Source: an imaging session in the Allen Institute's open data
# Cells in the middle layers of mouse visual cortex follow where the eye points

For five minutes of this session a mouse ran in front of a blank grey screen. There was nothing on it to see, yet some neurons in its primary visual cortex switched on for many seconds, fell silent together, and gave way to another set. The switches came when the eye moved. One set was active while the eye pointed toward the nose, the other while it pointed toward the temple. Together they typically gave the eye's position to within about 2°, and most kept the same preferences during gratings, spots, photographs and film.

This happened at a depth usually described as the cortex's port of entry for the retinal image. What follows describes that gaze signal, whose source may or may not be visual, and the circuit it sits in. Unless credited to other work, every number comes from one hour in one mouse.

## The circuit and the experiment

Signals from the retina pass through the thalamus and arrive most densely in layer 4 of primary visual cortex (V1). Just below lies layer 5, whose cells send output to other cortical areas and to the midbrain. Each cell responds to a small part of the retina, its receptive field. When the eye turns, that field sweeps across the world. To know where an object lies relative to the head, the brain must therefore combine the retinal image with the position of the eye.

The Allen Institute's V1 Deep Dive project imaged six planes, 338 to 418 µm deep, in a 115-day-old female mouse. These depths probably span layer 4 and the top of layer 5. Excitatory neurons carried GCaMP6s, a slow calcium indicator, and were sampled six times a second. Activity is given as a percentage rise in fluorescence. Many cells appeared in several planes, so the 1,827 outlined cell bodies amount to about 961 neurons, whose depths are approximate.

The mouse was head-fixed and had no task. It saw drifting gratings, either full-screen or in a 30° patch, as well as scattered light and dark spots, photographs and a two-minute film. It ran for 63% of the time and made 618 saccades, the quick jumps of the eye. These were mostly horizontal, about 9° in size, and ten times more frequent during running than at rest. Eye angles are approximate, because they are scaled by how far receptive fields shifted on the screen, and the labels nasal and temporal assume the usual screen layout.

The visual responses were ordinary. Each kind of grating was discriminated by 38% of cells, 24% had a receptive field that spots could map, and 45% responded repeatably to the film. Activity was sparse. The median cell produced 0.8 large calcium events a minute, a typical event rose 27% and lasted 2.8 s, and about 6% of cells were in such an event at any moment. The most active tenth of the cells supplied 39% of this activity. Isolated spikes were probably missed.

## 1. Two opposed groups of cells track the eye

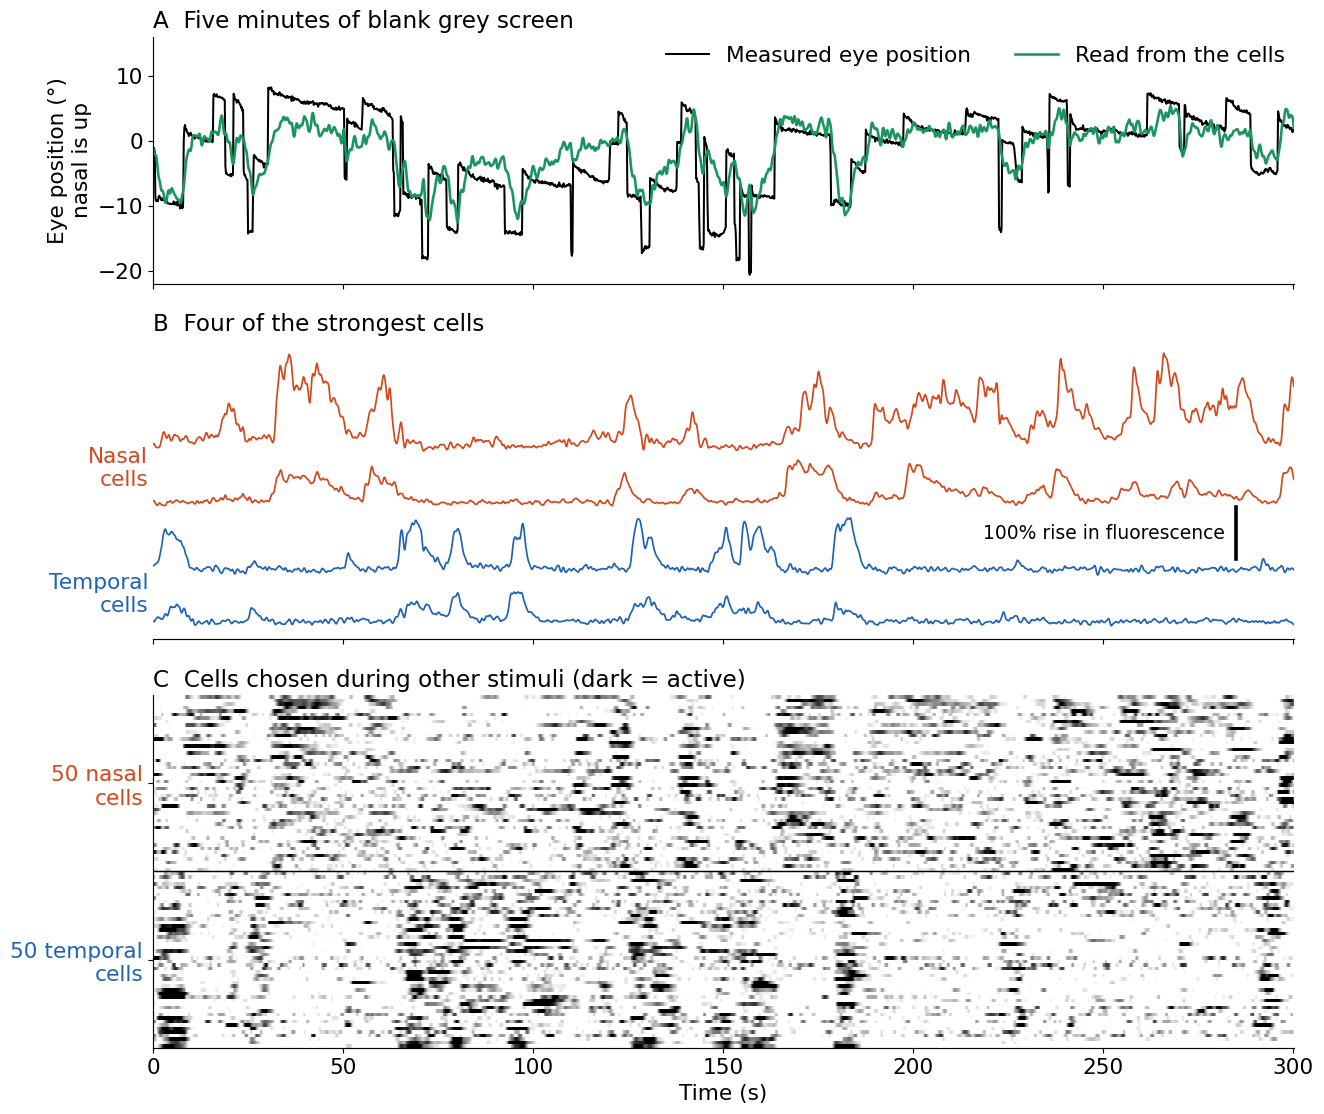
The activity of 356 cells, 37% of the population, depended on horizontal eye position, over and above running, pupil size and the brief response to each saccade. About ten cells would pass this test by chance. Of these gaze cells, 139 preferred nasal positions and 217 temporal ones. The two kinds were intermingled, and neighbours agreed hardly more often than distant pairs. About 300 cells also varied with the eye's much smaller vertical movements, but gaze here means horizontal position.

In most gaze cells the effect was small, with eye position accounting for about 1% of the fluctuation in the median one. It was stronger in 82 cells, whose correlation with eye position exceeded 0.15, and a few behaved almost like switches (panel B). On the grey screen, one averaged 80% above baseline with the eye nasal and 3% with it temporal. Another did the reverse, at 1% and 38%.

The preference largely carried over between stimuli. Of 85 cells with a clear preference both on grey and during patterned stimuli, 84 preferred the same side in both. A weighted sum of the cells, fitted only during patterned stimuli, followed the eye on the grey screen (panel A). The correlation was 0.79, or 0.88 allowing for the indicator's lag, against at most about 0.25 by chance. With that allowance its median error was 1.8°, compared with 4.7° for a fixed guess, although it understated large excursions. A hundred randomly chosen cells reached 0.76. When each patterned stimulus was held out in turn, the correlation ranged from 0.60 for the film to 0.84 for the grating patch.

Gaze was also the largest single pattern in what would usually be called spontaneous activity, here in a mouse that ran almost throughout. The leading shared fluctuation on the grey screen held 6% of the population's variance and correlated 0.85 with eye position. Because one group rises as the other falls, the population average shows it less clearly, being about a fifth higher with the eye temporal. The simplest explanation is a common input that pushes the two groups in opposite directions.

Arousal does not account for it. The pupil was wider during temporal gaze on the grey screen, but the cells still followed the eye at 0.76 with pupil, running and saccade responses discounted. Preferences were similar in running and at rest (correlation 0.69). Movement of the brain through the focal plane should brighten a cell in one plane while dimming it in another. Yet wherever overlapping outlines in adjacent planes both followed gaze, they changed the same way, in all 259 pairs. The surrounding neuropil, the mesh of axons and dendrites, also gave the eye's position (0.82), but its changes were about a fifth the size of those in the cell bodies.

## 2. The cells hold their activity while the eye holds still

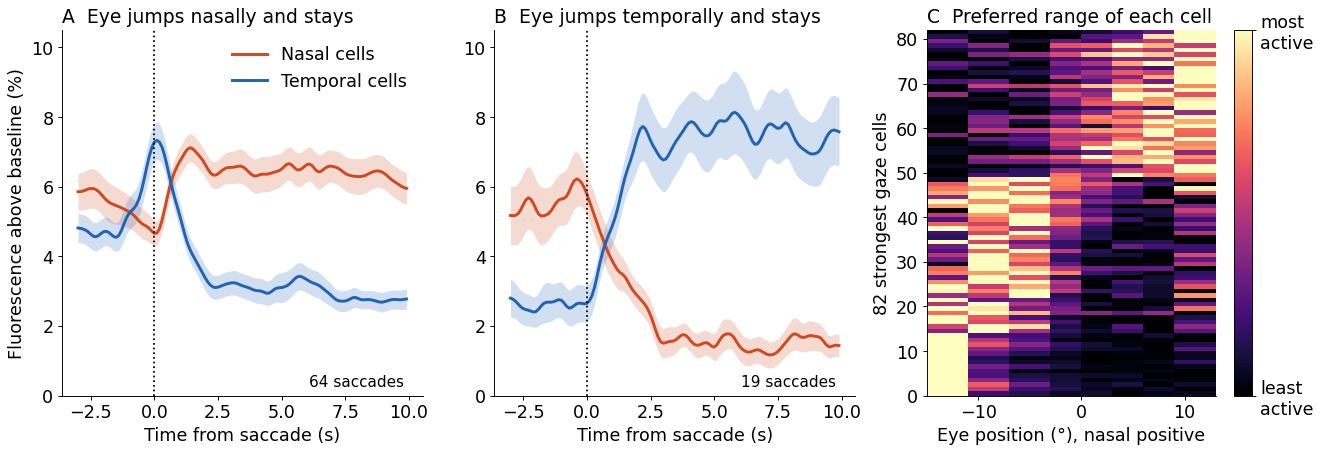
V1 is known to respond to saccades. Miura and Scanziani (Nature, 2022) found direction-selective responses that persisted with both retinas silenced and traced them to the pulvinar, a higher-order part of the thalamus. Those responses outlasted the movement by tens of milliseconds. The signal here lasts far longer.

When the eye jumped temporally and stayed for at least ten seconds, the 50 best temporal cells rose from 2.6% to 7.1%. Eight to ten seconds after the jump they were still at 7.3%. The 50 best nasal cells meanwhile fell from 5.6% to 1.6%. Nasal jumps reversed the order, and that too was held. Cells chosen during other stimuli behaved the same way. Many nasal jumps ended a brief temporal glance, which explains the blue bump just before them in panel A. The indicator fades within a second or two, so these plateaus imply continued firing.

The cells conveyed more than the direction of the last jump. Among grey-screen fixations that all followed a nasal saccade, they still tracked position at 0.82. Part of this grading comes from cells joining in at different angles (panel C, with cells ordered on one half of the data and shown on the other). Some temporal cells were already half active near the centre of the eye's range, while others needed about 10° of temporal gaze. This order repeated between halves for temporal cells (rank correlation 0.73), but not reliably for nasal cells (0.36). Hardly any of the 82 strong cells peaked within 3° of the centre, although that selection favours cells with one-sided tuning.

The change came promptly. After a saccade in either direction the neuropil brightened briefly, reaching half its peak at about 0.2 s. Nasal cells reached half their plateau at 0.54 s, and temporal cells at 0.76 s, but most of that delay is the indicator building up. Allowing for it, both groups switched on about 0.2 s after the saccade, within one imaging frame of the neuropil, and neither visibly led the eye. One possible arrangement is a brief input announcing the movement, alongside a steady, graded input that recruits cells with different thresholds.

## 3. The signal failed in two long rests

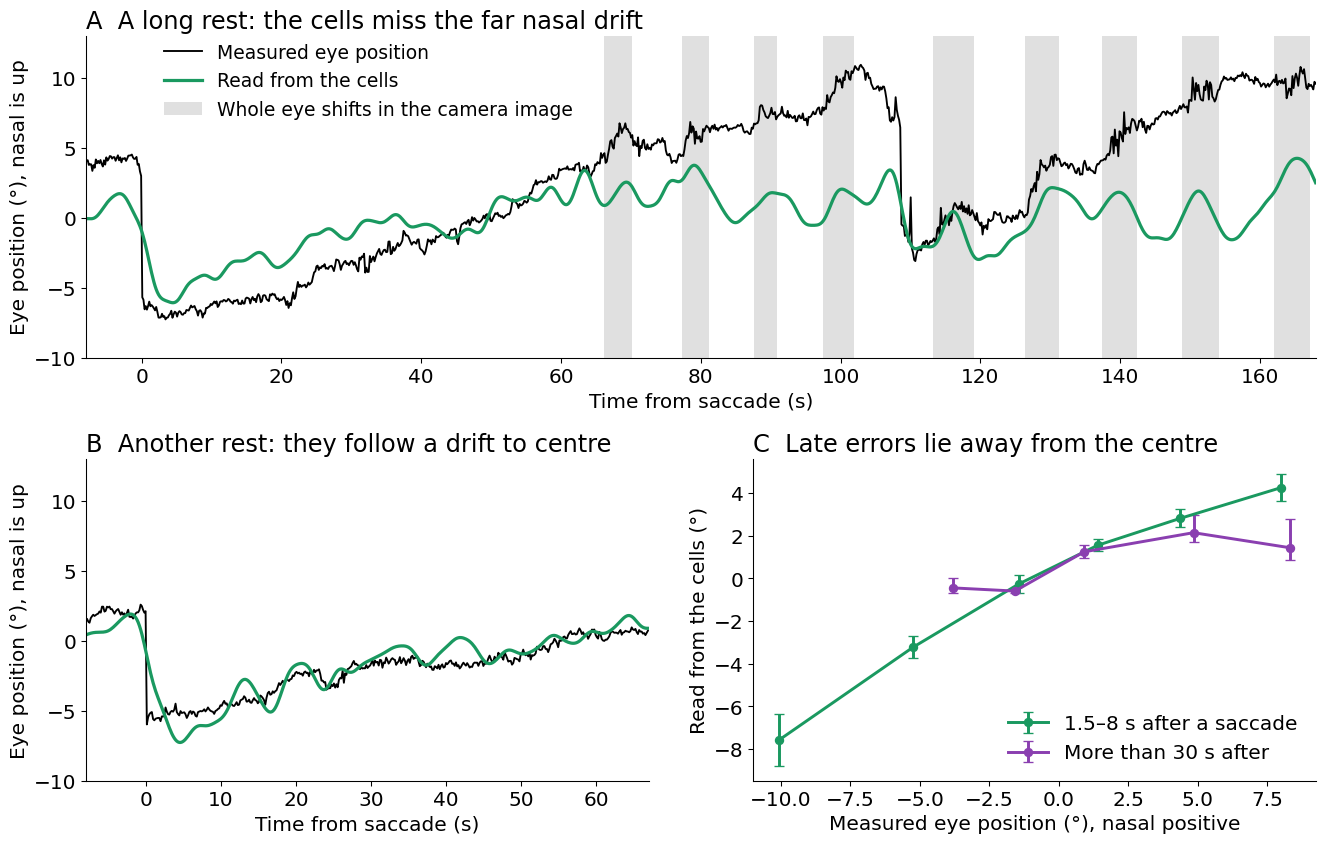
In long rests the pupil narrowed and the eye crept nasally, in one case by about 15° over 100 s (panel A). The cells registered the saccade that began this episode and followed the early return toward the centre. They then largely ignored the remaining drift. In two other rests, each about 70 s long, the eye drifted only as far as the centre, and the cells followed it throughout (correlations 0.85 and 0.94; panel B).

Across the session, the position read from the cells moved about 0.6° per degree of eye position during the first eight seconds after a saccade. It still moved 0.45° at 15 to 30 s. Beyond 30 s it moved only about 0.2°, in 12 long fixations (panel C). Nearly two-thirds of that late time, however, came from two rests in which the eye lay far nasal. Without them the figure was 0.53°, so a general fading with time is not established. Stillness alone did not abolish the signal either, since 20 saccades made at rest gave 0.51° per degree.

The cause of the two failures is open. Drowsiness may shut the input down, since the pupil then had less than half its usual area. The input may adapt, which would also mimic following an eye that drifts back to the centre. Or the measurement may be at fault. During the episode in panel A the whole eye repeatedly shifted in the camera image, which could distort its apparent angle.

## 4. Gaze and vision share the same cells

Gaze cells were about as visual as their neighbours. Receptive fields were found in 24% of both groups, and repeatable film responses in 44% and 46%. The nasal cell that rose to 80% on grey also responded to every class of stimulus, whereas its temporal counterpart passed none of the visual tests.

The two signals interacted. Full-screen gratings look much the same wherever the eye points, so they offer a fair test. In 88 cells sensitive to both gaze and gratings, activity during the best gratings was about 20% higher with the eye on the preferred side, for positions only 6° apart. Temporal cells carried this effect, gaining about 35%, while nasal cells gained an unreliable 5%. The increment was about six times larger for effective gratings than for ineffective ones. This resembles the gain fields known from primate cortex, in which eye position scales a visual response. A steady added input, passed through the threshold for spiking, could produce it.

The source of that input is a guess. It could be a copy of the command that holds the eye, or feedback from the eye muscles, perhaps relayed by the pulvinar. It might not concern the eye at all. Meyer and colleagues (Current Biology, 2020) found that 97% of saccades in head-fixed mice came with an attempted turn of the head. Neck effort was not measured here.

A visual origin also remains possible, because turning the eye moves the screen's border and any unevenness in its brightness across the retina. Some evidence weighs against this. The receptive fields lay well inside the screen's side edges. A cell's preferred side was unrelated to whether it favoured light or dark spots (correlation −0.08 in 87 cells). Preferences also survived changes of the picture, although best when the screen stayed mostly grey. Of the 80 clearest cells on grey, 96% kept their side during spots, against 73% during full-screen gratings. Saccades in darkness would settle the matter, but the apparent darkness after the stimuli held only a few, mostly brief glances.

## 5. Running lifts the population, and large gratings hold it down

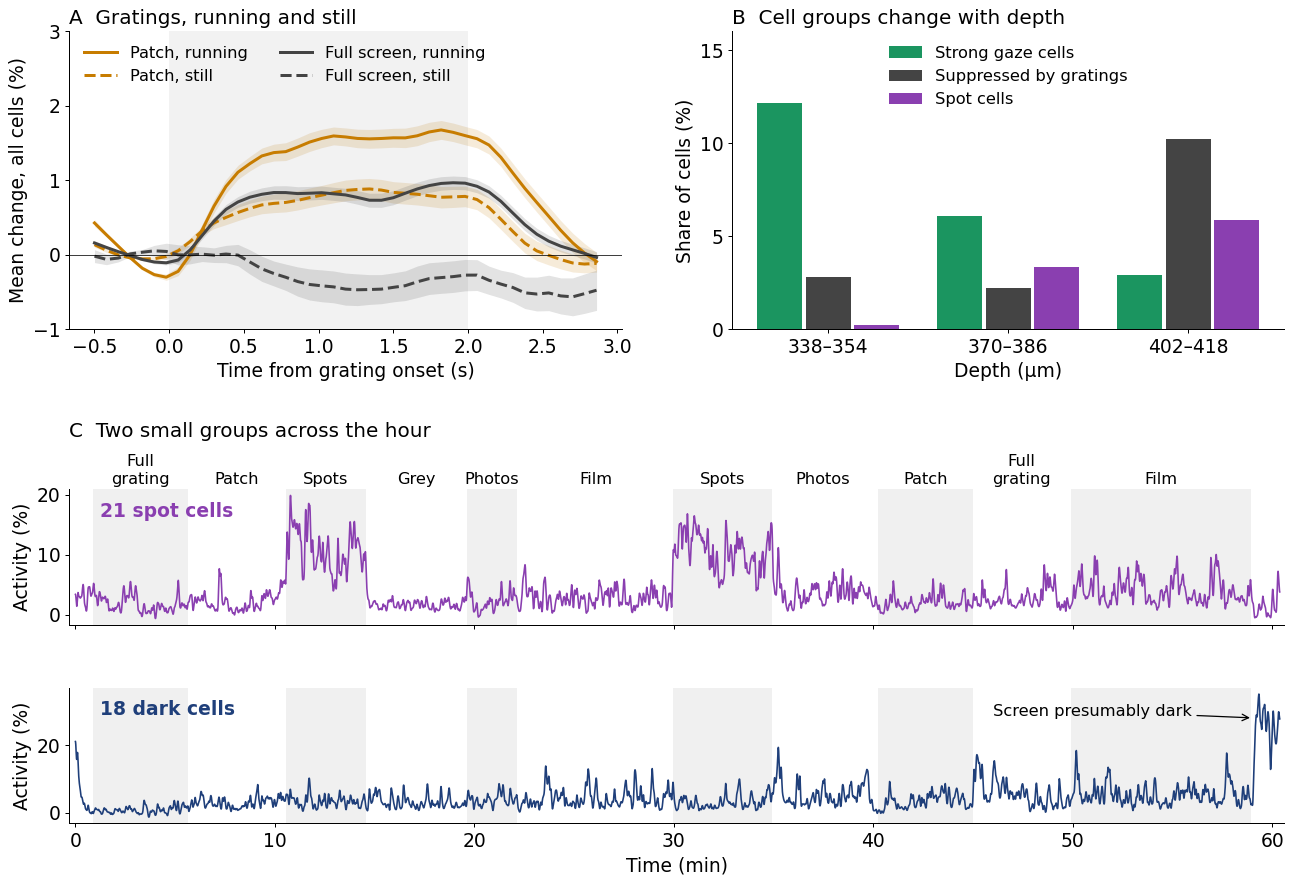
Running worked differently from gaze. It affected 473 cells, and 465 of them became more active. The neuropil brightened too, and discounting it entirely leaves about 330 cells, four in five of them raised. The typical strength of the two influences on single cells was about equal, but running moved most of its cells one way while gaze divided them.

Running doubled the population's average response to the grating patch, from 0.8% to 1.5% (panel A). The full-screen grating covered far more of the retina yet produced only 0.8% during running. At rest it produced no net rise at all (−0.3%), although tuned cells still answered their preferred gratings. That last figure rests on 26 trials and may include a decline in activity after the mouse stopped.

Among cells tuned to the patch, 78% responded less when their best grating filled the screen, and their mean response fell by 46%. Other cells preferred the large grating, however. With each size allowed its own best direction and stripe width, tuned cells as a whole reached equal peaks for the two. A large grating thus changes which cells respond and lowers the total, while leaving the best responses intact. The probable mechanism, known from other work, is inhibition recruited from the surrounding visual field, which running partly relieves.

## 6. The mix of cells changes within 80 µm

Strong gaze cells made up 12% of the upper two planes, 6% of the middle two and 3% of the deepest two (panel B above). The gradient appeared in both halves of the session. It also held among the cells with the cleanest signals, so poorer imaging at depth is an unlikely cause. Weak gaze effects occurred at every depth.

Two other groups ran the opposite way. Thirty-five cells were suppressed by full-screen gratings and, as a group, were most active on the grey screen. They formed 10% of the deepest two planes and 2.5% of the rest.

Another 21 cells were at least twice as active during the first block of scattered spots as during any other stimulus in the first half of the session. They repeated this twenty minutes later, averaging 10.5% during spots and 2 to 4% during photographs, gratings and film (panel C). Eighteen had mappable receptive fields, and 20 lay at 370 µm or deeper. They seem to prefer a small object on an empty background, as would a cell with a strongly inhibitory surround.

Cell bodies were also about a fifth larger in area in the deepest planes. These changes would fit a crossing from layer 4 into layer 5, which would place most of the strong gaze cells in the input layer. No anatomical marker confirms that boundary.

## 7. A few cells switch on when the screen seems to go dark

After the last film the pupil grew almost fourfold in area from its drowsy size, and raw fluorescence in the typical cell dropped by 11%, perhaps partly through loss of stray screen light. Both suggest that the screen went dark, although this was not logged. Eighteen cells, picked out in this period, brightened instead. They rose from an average of 4% during the stimuli to 26%, and stayed up for the remaining 70 s or so with little decline.

More than half of the 18 were also unusually active in the first six seconds of the recording, when the pupil was again very wide, compared with 9% of other cells. Arousal is a poor explanation, since the group stayed at 4% when the pupil was wide in front of the lit screen. Only one was a strong gaze cell. These cells may receive a sustained darkness signal from the retina, or may be released from inhibition that light normally maintains.

## What the session adds up to

This piece of cortex carries slow signals alongside its responses to pictures. Running raises the activity of up to half the cells. A few cells appear to report darkness. Two intermingled groups, strongest at the probable depth of layer 4, divide the range of gaze between them and hold their activity for as long as an alert fixation usually lasts. A downstream neuron sampling about a hundred of these cells could learn roughly where the eye is pointing. Whether the mouse uses that information, and whether it comes from the eye, the neck or the edges of the scene, this session cannot say.

